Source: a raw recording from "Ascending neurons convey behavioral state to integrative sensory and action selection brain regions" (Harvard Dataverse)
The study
Ascending neurons project from the fly's ventral nerve cord to the brain. The authors image their axons by two-photon microscopy in tethered, behaving adult Drosophila, to learn what these neurons encode and where they send it.

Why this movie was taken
It is one recording of a screen; one representative video was made for each of 50 driver lines, which label different neurons and are not each other's controls. Top: side camera, adult female facing right on a spherical treadmill. Bottom: simultaneous cross-section of the neck connective. Cyan is OpGCaMP6f (calcium), red is tdTomato (activity-independent), whitish is both bright. White outlines and magenta numbers are burned-in axon ROI marks and can hide part of an axon. Width about 0.18 µm/pixel; vertical and camera scales unknown. 300 frames at 30 frames/s (0 to 9.97 s), but the two-photon image updates only about 2.5 times/s. No CO2 puff is recorded. The window, seconds 114-124 of a compressed 150 s composite, was picked automatically from fluorescence traces. Speckle is noise and can mask small changes; black margins are probably padding or motion correction. The fastest leg steps are barely resolved.

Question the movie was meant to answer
Does calcium in these axons change with what the fly is doing, and if so, during which behaviors?

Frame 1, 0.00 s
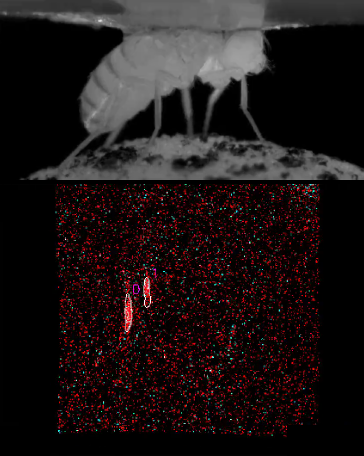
The system is a sensory-motor reporting line: ascending neurons in the fly's ventral nerve cord, where leg and body movements are organised, send axons through the neck connective to the brain. Spikes travelling up these axons open voltage-gated calcium channels, and calcium binding makes OpGCaMP6f brighter. tdTomato marks the same axons regardless of activity, so GCaMP rising relative to it suggests firing, whereas both changing together suggests tissue movement. MAN probably refers to the moonwalker ascending neurons. In other work, activating them together with the moonwalker descending neurons prolonged backward walking, but when a dorsal pair was recorded, calcium rose as flies extended all six legs to push down on the ball (PMC6197219). The experiment asks which of the fly's freely chosen actions accompany activity here.

At this moment the fly appears to be standing: its visible legs reach the ball in a wide, supporting stance, the abdomen slopes down behind, and no extended proboscis is evident. One frame cannot exclude a slow step. Two labelled axon profiles lie close together in the connective, possibly the left and right members of that dorsal pair; tdTomato fills much of both, with only a little GCaMP signal above the speckle, so calcium is probably low. Because the indicator lags spiking and the two-photon image refreshes only every 0.4 s or so, calcium changes should be matched to bouts of behavior rather than to single steps.

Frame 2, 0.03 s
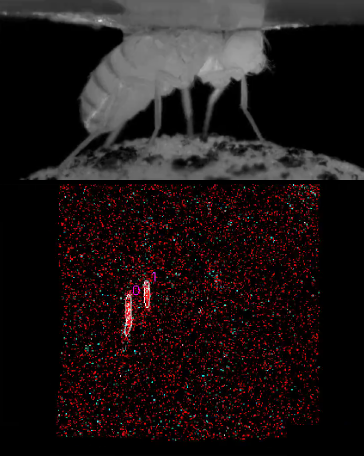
The fly keeps standing: every visible leg holds the same contact with the ball, and the ball's surface pattern has not turned beneath it. Over only 33 ms this cannot rule out a very slow posture change, but it makes a fast step less likely. Standing still takes work, since leg motor neurons must keep supporting muscles active.

The two-photon image has refreshed, giving a second sample of the ascending axons during this stance. tdTomato still dominates both profiles, and the few GCaMP flecks in and below the longer one are no stronger than the surrounding speckle, so calcium shows no convincing rise. The profiles and their outlines differ slightly in shape and position, probably because the connective shifted or the ROIs were redrawn on a noisy scan, not because the axons changed. Two quiet samples provide a provisional resting baseline, though weak firing could be hidden in the noise.

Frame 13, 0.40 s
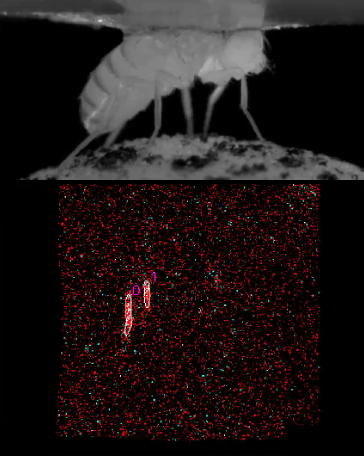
The fly holds its stance for the whole interval: every visible leg keeps its foothold and the ball's surface pattern stays put, so neither a step nor a slow posture shift is resolved. Nearly 0.4 s without movement is long enough to count as a real standing bout rather than a pause caught within a stride. Known insect physiology suggests that tonic leg motor output, adjusted by feedback from joint and load sensors, is probably holding the posture.

The axons have not been sampled again, because the two-photon picture is the same one that appeared at 0.03 s. Its unchanged tdTomato and weak GCaMP therefore cannot show that calcium stayed low throughout this time. The resting baseline still rests on two noisy samples, but the behavior beside it is now more firmly established as standing.

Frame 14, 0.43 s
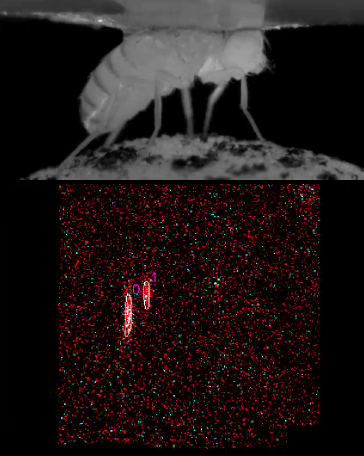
The ascending axons have now been sampled a third time in the same standing bout, and they still look close to rest. tdTomato dominates both profiles. The longer axon has a few more pale pixels and GCaMP flecks along it, and the shorter one has a single pale spot, but these are no larger than the differences between earlier scans and partly merge with the drawn outlines. A small calcium rise in the longer axon is possible; it would need to persist or grow in the next scan to count as activity.

The fly has kept every visible foothold, and the ball has not turned, so no movement accompanies these flecks. Standing, with the steady leg-muscle output and load feedback it probably requires, therefore does not appear to drive these neurons strongly. If they are the moonwalker ascending neurons, low activity here would fit either a tie to backward walking or the reported tie to vigorous downward leg pushes (PMC6197219), but neither action has yet occurred to test them.

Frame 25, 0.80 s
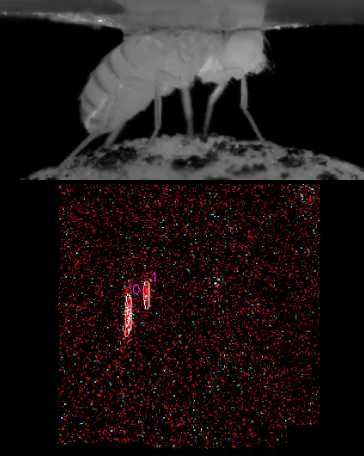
The fly is still standing: through 0.8 s every visible leg keeps its foothold, the abdomen holds its angle and the ball does not turn, so the bout has now lasted about twice as long with no step, grooming movement or abdominal bend in view. Stillness this sustained suggests that the leg motor circuits are in a stable postural state, probably with walking commands from the brain weak or absent, though neither is measured here.

The ascending axons have not been resampled, since the two-photon picture is the one that appeared at 0.43 s. The pale flecks in the longer axon therefore remain a single observation, and their presence now says nothing about whether calcium persisted. The next scan will test that possible small rise, and because the fly has not moved beforehand, any increase it shows could not be put down to a visible movement during this interval.

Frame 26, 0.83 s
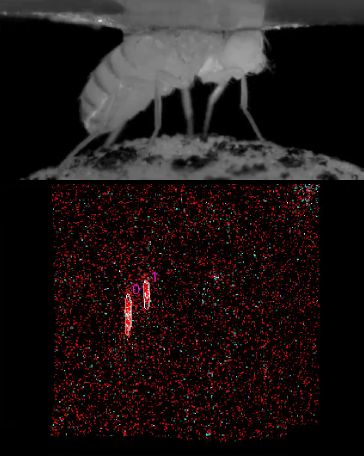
The ascending axons give a fourth sample in the same standing bout, and the possible calcium rise in the longer one has not grown. Some pale pixels remain along its middle, but tdTomato still fills most of the profile and the pale stretch is no broader than before. The shorter axon also stays mostly tdTomato, with one or two pale spots. Sustained firing should have let GCaMP accumulate between scans about 0.4 s apart, so the earlier flecks were more likely noise or weak resting fluorescence than the start of a response, although low-rate firing remains possible.

The fly still holds every foothold and the ball has not turned, so the axons' near-resting state continues to accompany quiet stance. The scan's borders have moved while the axons stay in register, probably because motion correction followed a small shift of the connective within the neck; this is not evidence of axonal activity.

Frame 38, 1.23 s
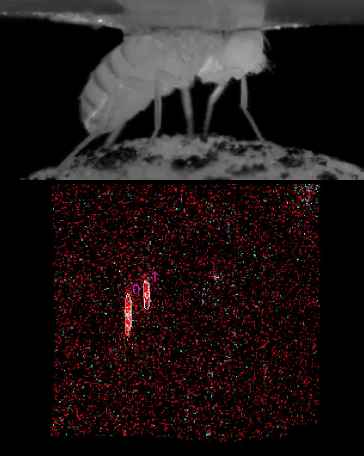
The fly remains in quiet stance: between 0.83 and 1.23 s no visible leg lifts or slides, the abdomen and head hold their positions, and the ball does not turn. The standing bout now spans the whole 1.2 s seen so far, so the leg motor circuits are probably still in the same postural state, with no sign of a step being prepared in the limbs.

The ascending axons have not been resampled, as the two-photon picture is the one that appeared at 0.83 s. Calcium near rest is therefore supported by four scans up to that point, and nothing is known about these axons since. Because stance has been unbroken throughout, the next scan can be compared directly with the earlier ones: a GCaMP rise without tdTomato would then suggest activity that precedes visible movement or arises without it.

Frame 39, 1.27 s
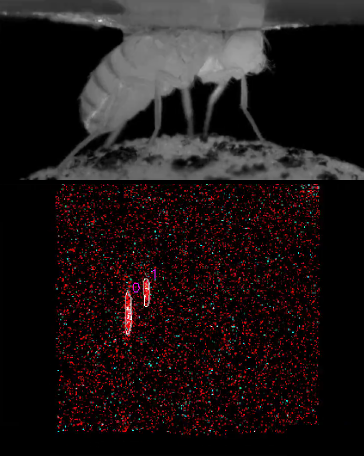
The ascending axons have been sampled a fifth time in the same stance and remain close to rest. tdTomato still fills most of both profiles. The longer axon again has a few pale pixels along its middle and lower part, and the shorter one has only isolated spots. Pale pixels have now appeared in the longer axon in three successive scans without clearly spreading, which makes weak resting GCaMP fluorescence somewhat more likely than chance speckle alone. Resting calcium, or low-rate firing held at a steady level, could produce this, and the scan cannot separate the two.

The fly keeps every foothold and the ball stays still, so the calcium rise that might have preceded a movement has not appeared. Five scans across about 1.3 s now agree that quiet stance, despite the load feedback it probably generates, is not accompanied by strong activity in these neurons.

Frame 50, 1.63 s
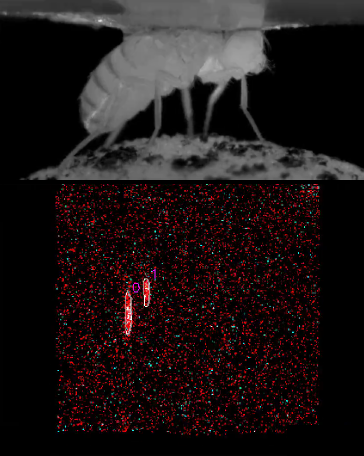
The fly stays in quiet stance through 1.63 s: no visible leg lifts, the abdomen keeps its angle and the ball does not turn, so the standing bout now covers the entire record. The leg motor circuits are probably still supplying steady postural output, with nothing in the limbs to suggest that walking or grooming is about to begin.

The ascending axons have not been resampled, since the two-photon picture is still the one from 1.27 s, and the pale pixels in the longer axon add no evidence that its calcium persisted. A short burst since then would not necessarily be missed, because GCaMP6f signals in neurons typically take a few hundred milliseconds to decay, and the next scan could catch the tail of one; a few isolated spikes would probably be lost in the speckle.

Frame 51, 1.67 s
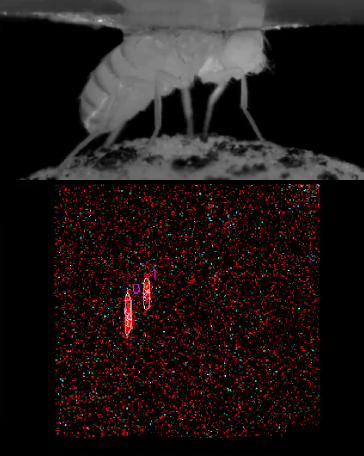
The ascending axons stay near rest in a sixth scan, which shows no sign of the decaying tail that a strong burst since 1.27 s would probably have left. tdTomato still fills most of both profiles. In the longer axon the pale pixels lie in the middle and lower part again, without spreading. In the shorter axon a small pale group now sits near its middle, but it is no larger than earlier scan-to-scan differences. If both axons carried a shared rise in firing, GCaMP should brighten along each of them in successive scans, so this group needs repeating before it counts as activity.

The fly keeps every visible foothold and the ball has not turned, so quiet stance continues. The steady axons extend the resting baseline to about 1.7 s, but they cannot yet show which behavior, if any, recruits these neurons, because the fly has offered only one.

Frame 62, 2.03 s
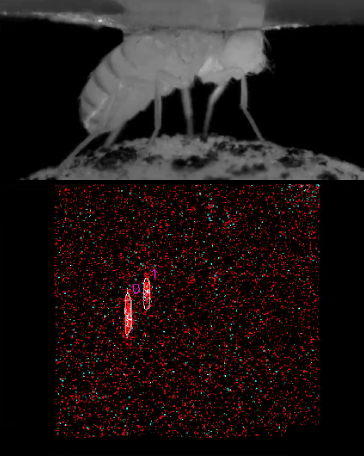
The fly keeps standing through 2.03 s: every visible leg holds its foothold, the abdomen and head stay in place and the ball does not turn. Two seconds without a step, grooming stroke or abdominal bend suggests that the leg motor circuits are still holding a steady posture.

The ascending axons have not been resampled, since the two-photon picture is the one from 1.67 s. The small pale group in the shorter axon therefore remains a single observation, and its presence now does not mean that calcium there persisted. Because no visible movement has occurred since that scan, the next one will again test the axons against stance alone. If the group is still there and has spread, shared or rising activity without visible movement becomes plausible; if it is gone, speckle is the likelier explanation.

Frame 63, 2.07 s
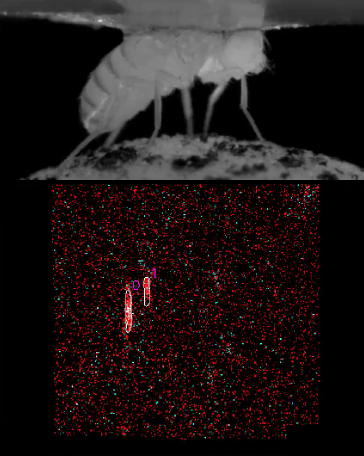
The ascending axons remain near rest in a seventh scan, and the test set by the previous one comes out against activity: the small pale group in the shorter axon has gone, leaving tdTomato with little GCaMP, so speckle is its likelier explanation. The longer axon still has a pale patch near its middle, over tdTomato that fills most of the profile. That patch has kept roughly the same place and extent across several scans, which fits steady resting GCaMP fluorescence better than a response building up, although part of it may come from the drawn outline. The two axons therefore show no shared rise.

The fly keeps every visible foothold and the ball has not turned, so quiet stance continues past 2 s. Postural load on the legs still appears insufficient to drive these neurons strongly; what does recruit them cannot be judged until the fly moves.

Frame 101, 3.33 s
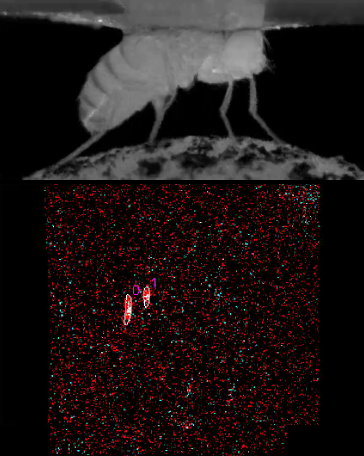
The fly breaks its stance with a short backward bout and then reverses into forward walking. It stands until about 2.67 s, when a foreleg lifts. By 2.87 s that leg reaches far ahead, while the ball turns toward the head under the planted feet, as expected if stance legs push the body backward. Around 3.0-3.15 s the forelegs are drawn under the body and the ball sits lower beneath it, so the legs are probably pushing down. From 3.07 s the ball turns tailward through 3.33 s, which marks forward walking, and a hind leg ends far back. The leg circuits have probably switched from postural output to stepping whose direction can reverse within a tenth of a second.

This is the first real test of the moonwalker ideas. In other flies, the dorsal moonwalker ascending neurons brightened around rapid back-and-forth ball rotations made as the legs pushed down (PMC6197219), which this episode resembles. So far both axons show at most a little more pale overlap of GCaMP with tdTomato. The increase is small, tdTomato remains strong and the profiles have shifted and shortened, so tissue movement could contribute; the next scans must show it persisting.

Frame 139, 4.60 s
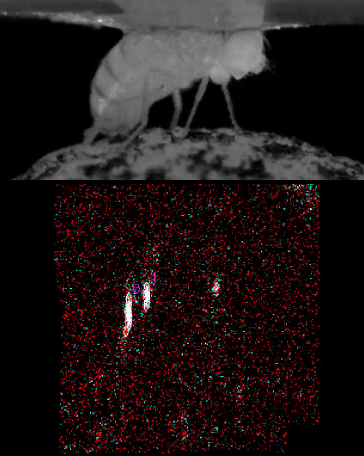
Both ascending axons now show a convincing calcium rise. Beginning with the scan that appears at 3.70 s, pale overlap spreads through the profiles over three scans, until GCaMP accompanies tdTomato along nearly all of both at 4.60 s, with the displayed GCaMP signal roughly doubled relative to tdTomato. The axons shift and a third, unnumbered profile appears in the connective, so tissue motion probably alters the sampled plane; but tdTomato was as strong during stance with little GCaMP, which makes motion alone unlikely.

The fly rocks the ball rather than walking steadily one way. It continues forward to about 3.53 s, pushes backward until 3.80 s, drives quickly forward until 3.97 s, then makes smaller reversals. The abdomen lowers from about 3.7 s and reaches the ball by 4.0 s, while the ball comes to lie closer to the body. The forelegs mostly hold their footing until a hind leg is flung up behind at 4.40 s; by 4.60 s that leg is down and the ball has moved tailward, a forward shift. Fast reversals match those reported around activity in these neurons, but no downward displacement of the ball accompanies the high calcium here. Calcium may lag earlier pushing, or report abdominal bending or general exertion; these cannot yet be separated.

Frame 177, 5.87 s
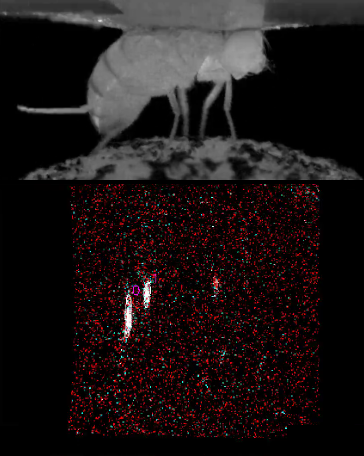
Both ascending axons keep their calcium high while the fly moves intermittently, so GCaMP is reporting a sustained bout rather than individual steps. In each of the three new scans GCaMP overlaps tdTomato through much of both profiles, well above the stance baseline. The longer axon's tail comes and goes, and the third profile disappears and then returns mostly tdTomato, so the connective is still shifting through the imaging plane; small differences in brightness should not be read as changes in firing.

The fly pushes backward from 4.63 to 4.93 s as its forelegs gather under the body, then edges forward while one foreleg is raised at 5.04 s; that leg is replanted by 5.24 s. The legs and ball then nearly pause until 5.67 s, with the abdomen bent down against the ball and calcium still high. From about 5.77 s a hind leg is held straight out behind, and by 5.87 s the abdomen tip has lifted from the ball. Continued firing or slow indicator decay could bridge so short a pause. High calcium without travel in either direction keeps exertion and abdominal posture plausible drivers.

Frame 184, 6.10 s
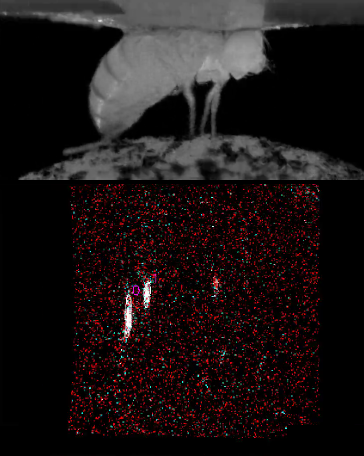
The fly turns the hind-leg extension into a step, and the pause ends in a forward push. The leg held out behind swings down between 5.87 and 5.94 s and reaches the ball by 6.00 s, while the front legs keep their footing. At 6.07 s another leg, probably a middle leg, is lifted and reaches forward under the thorax, and the ball begins to turn tailward. By 6.10 s it is turning much faster, and the front feet are gathered closer together and carried toward the tail, as expected if stance legs drive the body ahead. The abdomen stays bent, although its tip is held clear of the ball for most of this interval.

The ascending axons have not been resampled, since the two-photon picture is still the one from before this step. Their high GCaMP was therefore recorded earlier, and whether firing continues through it awaits the next scan. The isolated hind-leg lift and replacement probably reflect limb repositioning rather than a regular walking rhythm.

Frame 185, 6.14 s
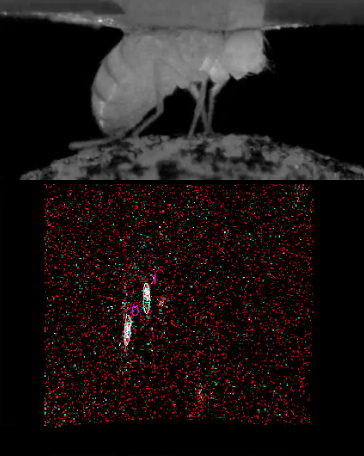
The fly continues its fast forward push. Between 6.10 and 6.14 s the ball's dark patches move together toward the tail, and the front feet are drawn back in the same direction, as expected if stance legs sweep backward to drive the body ahead. A bent leg, probably a middle or hind leg, now reaches the ball just in front of the abdomen tip. A single push of this kind does not establish sustained forward walking.

The newly refreshed scan still shows GCaMP overlapping tdTomato through much of both ascending axons, so calcium stays above the stance baseline. The shorter axon's lower part is less filled and the third profile is no longer where it was; with the connective shifting again, neither need mean less firing. Indicator lag prevents crediting this signal to the step itself, but persistently high calcium through mixed movements weakens an exclusively backward-walking account.

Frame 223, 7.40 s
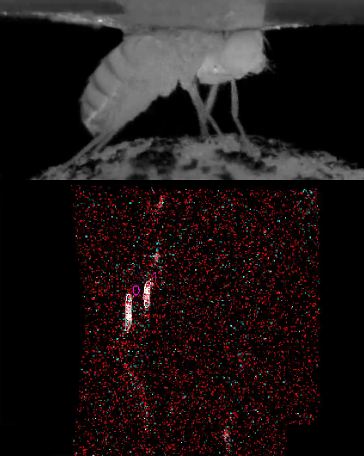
The fly moves from another near-pause into vigorous backward walking, and both ascending axons still carry calcium above the stance baseline. A hind leg is flung up and held out behind at 6.34 s, lowered by 6.57 s and held back again by 6.77 s, while the ball comes nearly to rest. From 6.80 to 7.03 s, and again from 7.17 to 7.37 s, the ball turns rapidly toward the head as the forelegs swing ahead in turn, as expected if each stance leg pushes the body backward. The abdomen also uncurls, with its tip well clear of the ball by 6.97 s.

In the scan shown at 6.57 s, the longer axon's profile shortens and the shorter one looks more tdTomato-rich; GCaMP overlap is broad again in both at 6.97 and 7.40 s, though below its level during the earlier bent-abdomen phase. Firing may have dipped in the pause and recovered with stepping, but new faint profiles show the imaging plane shifting. Raised calcium after the abdomen uncurls weakens abdominal lowering as the sole driver, although decay from the earlier high level could contribute.

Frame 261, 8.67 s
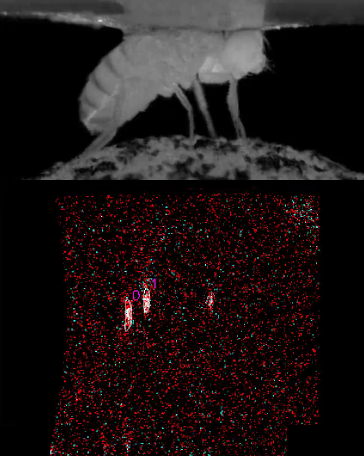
The fly keeps walking backward while calcium falls in both ascending axons, so backward stepping alone does not seem enough to hold them active. Backward bouts run from 7.50 to 7.70 s and 7.80 to 8.03 s: the ball turns toward the head, and the forelegs repeatedly reach ahead and are replanted, one stretched far forward at 7.84 s and another at about 8.10 s. Only a small forward shift follows, from 8.17 to 8.30 s, when planted feet and ball drift tailward together. The fly then nearly stops, a middle leg probably swings forward, and a new backward movement begins by 8.60 s. The abdomen stays raised.

The scans shown at 7.84 and 8.24 s are richer in tdTomato with less GCaMP overlap; pale overlap broadens slightly at 8.67 s, more clearly in the shorter axon. The displaced, shortened profiles at 7.84 s could reflect tissue motion, but strong tdTomato along both axons at 8.24 s makes signal loss from leaving the plane less likely. Firing probably dropped. Both low scans were already on screen before the forward shift began, so that shift cannot explain them. The fall during repeated backward walking argues against a simple backward-walking signal, and fits a report tied to bent-abdomen or pushing postures, though indicator lag and only two low scans leave this tentative.

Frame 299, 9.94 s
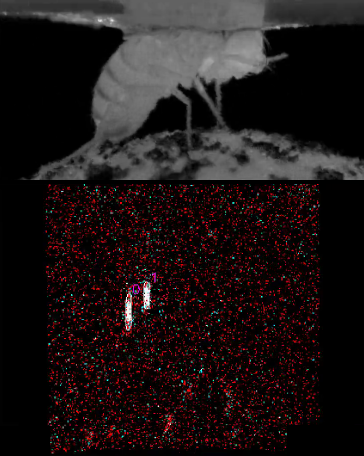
Both ascending axons recover from the recent dip and reach one of the strongest calcium states so far. GCaMP overlap is patchy in the scan shown at 9.10 s, broadens by 9.50 s and fills nearly all of both profiles in the scan that appears at 9.77 s and is still shown at 9.94 s. The third profile comes and goes as the connective shifts, so some brightening may be focal, but the spread of GCaMP over tdTomato in both axons makes renewed firing likely.

The fly reverses again and again: backward until about 8.77 s, forward from 8.80 to 8.97 s, then, after a short pause, backward from 9.17 to 9.67 s over several foreleg strides. The abdomen begins to bend down near 9.57 s. Between 9.77 and 9.87 s the ball rises abruptly toward the body while several feet hold it, then drops, and by 9.94 s it shifts tailward. As at 3.70-4.60 s, calcium is strongest once the abdomen is lowered and the ball lies closer to the body. Backward walking also precedes this rise, but calcium had fallen during similar backward walking before 8.1 s, so abdominal posture or the effort of the legs against the ball fits better than travel direction. These remain correlations.

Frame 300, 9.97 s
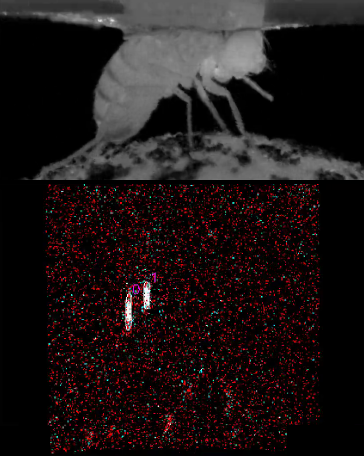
The fly repositions its forelegs very quickly while its rear support stays in place. In about 33 ms, the foreleg stretched ahead at head height is gone from there. One foreleg now stands bent with its foot nearer the head, and another points forward and down below the head. Probably the extended leg has landed as its partner lifted, but the exchange is too fast to follow each leg. The ball's dark patches barely move and the abdomen stays steeply lowered, so this looks like foreleg swing or repositioning rather than a propulsive stroke in either direction.

The ascending axons have not been resampled, so their high GCaMP belongs to the scan already on screen and cannot be a response to this step. Overall, calcium was low through more than 2 s of standing and rose in both axons once the fly became active, but it fell during repeated backward walking with the abdomen raised and was strongest with the abdomen lowered. That argues against a simple readout of walking direction; abdominal posture and leg effort against the ball remain unseparated.

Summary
Ascending neurons carry information about the body from the ventral nerve cord to the brain. Firing raises axonal calcium and brightens OpGCaMP6f, while tdTomato marks the same axons regardless of activity. From 0 to about 2.67 s the fly stands with every visible foothold fixed. Scans through 2.07 s show both axons mostly tdTomato, so calcium is near rest. The fly then moves backward (2.73-3.03 s), forward (3.07-3.53 s) and through further fast reversals. GCaMP overlap rises clearly in the scan at 3.70 s and extends along nearly all of both axons by 4.60 s. It stays high until about 6.14 s through brief pushes in both directions, near-pauses and hind-leg extensions, with the abdomen mostly bent down. From 6.80 to 8.03 s the fly walks backward in repeated bouts with the abdomen raised; calcium is still elevated at 7.40 s but falls in the scans at 7.73 and 8.13 s. It recovers gradually from 8.53 s through another forward reversal and a backward bout (9.17-9.67 s), and is strong in both axons by 9.77 s, as the abdomen bends down and the ball rises toward the body. Slow scans and indicator lag tie calcium to bouts, not steps.

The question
Partly. Calcium does change with behavior: it is low in both axons during quiet stance (0.00, 0.83 and 2.03 s) and high during parts of the active period (4.60, 6.10 and 9.97 s). Displayed GCaMP relative to tdTomato roughly doubles while tdTomato stays strong, so tissue motion alone is an unlikely cause; in a walking fly of another line (SS51017, different neurons and not a control) that balance changes little. Walking itself is not sufficient, because calcium falls during repeated backward walking (7.50-8.03 s), before the small forward shift at 8.17 s. High calcium goes best with a lowered abdomen and with the ball lying closer to the body. Published recordings tie the dorsal moonwalker ascending neurons to six-leg pushes on the ball with fast back-and-forth rotations (PMC6197219). The reversals here fit, but the ball sits visibly lower only briefly, near 3.0-3.15 s, before the main rise. There is only one stance-to-movement transition and two high-calcium periods, so posture and effort remain unseparated. No grooming or puff response was identified.

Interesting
1. Calcium stays high through the near-pause at about 5.24-5.67 s. The neurons could encode a lasting posture or active state rather than leg movement. Confidence is low to moderate, since indicator decay could contribute. Faster imaging or electrical recording, aligned to many pauses, would test this.

2. The abdomen bends toward the ball during both strong calcium periods (4.0-5.7 s and from 9.57 s), whereas the amount of backward travel does not track calcium within the active period. The neurons may receive abdominal motor or proprioceptive signals, or report legs straining against the ball. Confidence is low to moderate, because calcium is still elevated at 7.40 s with the abdomen raised. Tracking abdomen angle, ball height and ball rotation in one regression, or moving the abdomen passively, could separate these.

3. The two axons rise, dip and recover together, suggesting shared input or coupling. In other flies, left and right dorsal moonwalker ascending neurons were almost perfectly correlated (r = 0.96; PMC6197219), so these may be such a pair. Confidence is moderate for the co-variation, given coarse sampling and shared tissue motion, and low for its cause. Ratio traces corrected with tdTomato, paired recordings and connectome tracing of common inputs would test it, as would asking whether turns make the axons differ.

